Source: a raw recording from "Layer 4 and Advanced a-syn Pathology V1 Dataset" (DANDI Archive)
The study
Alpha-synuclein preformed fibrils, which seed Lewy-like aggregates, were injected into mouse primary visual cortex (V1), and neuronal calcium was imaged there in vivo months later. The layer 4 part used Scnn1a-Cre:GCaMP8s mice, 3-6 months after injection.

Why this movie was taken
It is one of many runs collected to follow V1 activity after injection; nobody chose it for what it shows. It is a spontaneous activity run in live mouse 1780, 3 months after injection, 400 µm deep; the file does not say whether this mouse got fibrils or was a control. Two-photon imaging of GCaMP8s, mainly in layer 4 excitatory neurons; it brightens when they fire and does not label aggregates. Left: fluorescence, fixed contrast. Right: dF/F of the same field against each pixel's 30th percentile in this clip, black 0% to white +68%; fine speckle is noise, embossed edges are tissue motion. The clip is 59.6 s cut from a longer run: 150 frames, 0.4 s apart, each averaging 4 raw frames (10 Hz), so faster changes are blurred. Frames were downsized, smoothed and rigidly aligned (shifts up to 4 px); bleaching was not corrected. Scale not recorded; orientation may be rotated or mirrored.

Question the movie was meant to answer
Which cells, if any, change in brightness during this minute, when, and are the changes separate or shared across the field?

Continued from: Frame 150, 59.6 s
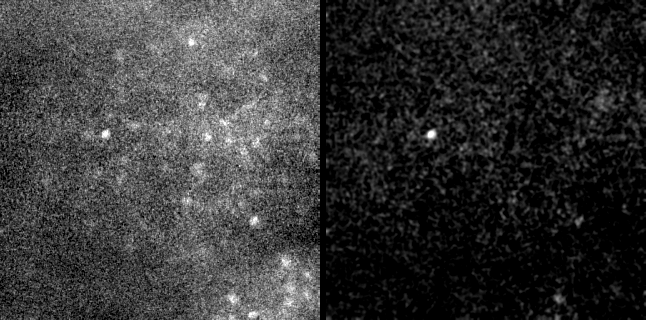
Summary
Layer 4 excitatory neurons receive thalamic and local input. When they spike, calcium enters and GCaMP8s brightens, then dims as calcium is cleared. In this spontaneous minute, firing was sparse and passed between scattered cells, several of which responded more than once. A side cell and an upper-centre cell rose together at 3.2-3.6 s; the same side cell fired far more strongly at 59.6 s. A cell beside the central cluster was active from 4 to about 8 s and again from 11.6 to about 20 s. Three different corner cells took turns: one at 8.4-12 s with a long weak tail, one from 23.2 to about 30 s, peaking at 25.2 s, and one at the border from 43.6 to 50.8 s. A cell near the upper edge fired at 5.6, 21.6 and 30.8 s, and another side cell at 21.2 and 30.0 s. The cell between centre and corner burst at 32.4-33.6 s, and two cells in and beside the cluster followed one another at 40.4-42.4 s. Around these events a diffuse signal rose and fell across the patch, often within a second, as at 37.2, 38.4 and 52.4 s.

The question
The movie largely answers it. Individual cells do change, and the clearest changes are separate and staggered. Some overlap, and a handful of cells step up together at 13.2-14.4 s, but at no moment were more cells raised together than independent timing would give. A small synchronous group could still be missed. The clearest events survive when the diffuse signal is low, so they are not neuropil contamination. Four of them reach the top of the display range, so their true size is not known. The diffuse signal is shared by the whole patch. The cells keep their visibility during most of its swings and brighten proportionally less than the tissue between them, which favours neuropil activity over refocusing or flickering illumination. Brief blurring at 6.8, 7.6 and 11.2-12.0 s does point to movement then, and slow dimming exaggerates the late silences. Nothing here tests an effect of fibrils.

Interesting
First, several cells stayed raised for 6-9 s: the cell beside the cluster, the border corner cell and the corner cell of 23-30 s. Repeated peaks within these episodes favour prolonged spiking over slow calcium clearance. I am fairly sure the rises are neuronal, less sure of the spike pattern. Full-rate traces over the whole run, then targeted electrical recording, could separate these.

Second, the diffuse signal rose and fell within one or two samples, with a weak tendency to repeat every 2-3 s, and often fell unevenly across the field. In other work neuropil calcium in mouse V1 is coherent over at least 200 µm (PMC5519560) and cortical neuropil calcium follows the local field potential (PMC9950142), while jGCaMP8 indicators give strong neuropil signals (PMC10060165). A network fluctuation is therefore my favoured reading, with moderate confidence. Field-potential recording, a calcium-insensitive second label and pupil or running measurements would test it.

Third, steady brightness did not predict activity: the side cell was faint between its two events yet gave one of the largest rises, while many bright cells barely changed. Resting brightness may reflect expression, resting calcium or focus more than current firing. I am fairly sure of the mismatch, but not its cause. Longer recordings with visual stimuli and later aggregate staining could show whether bright cells are less responsive.

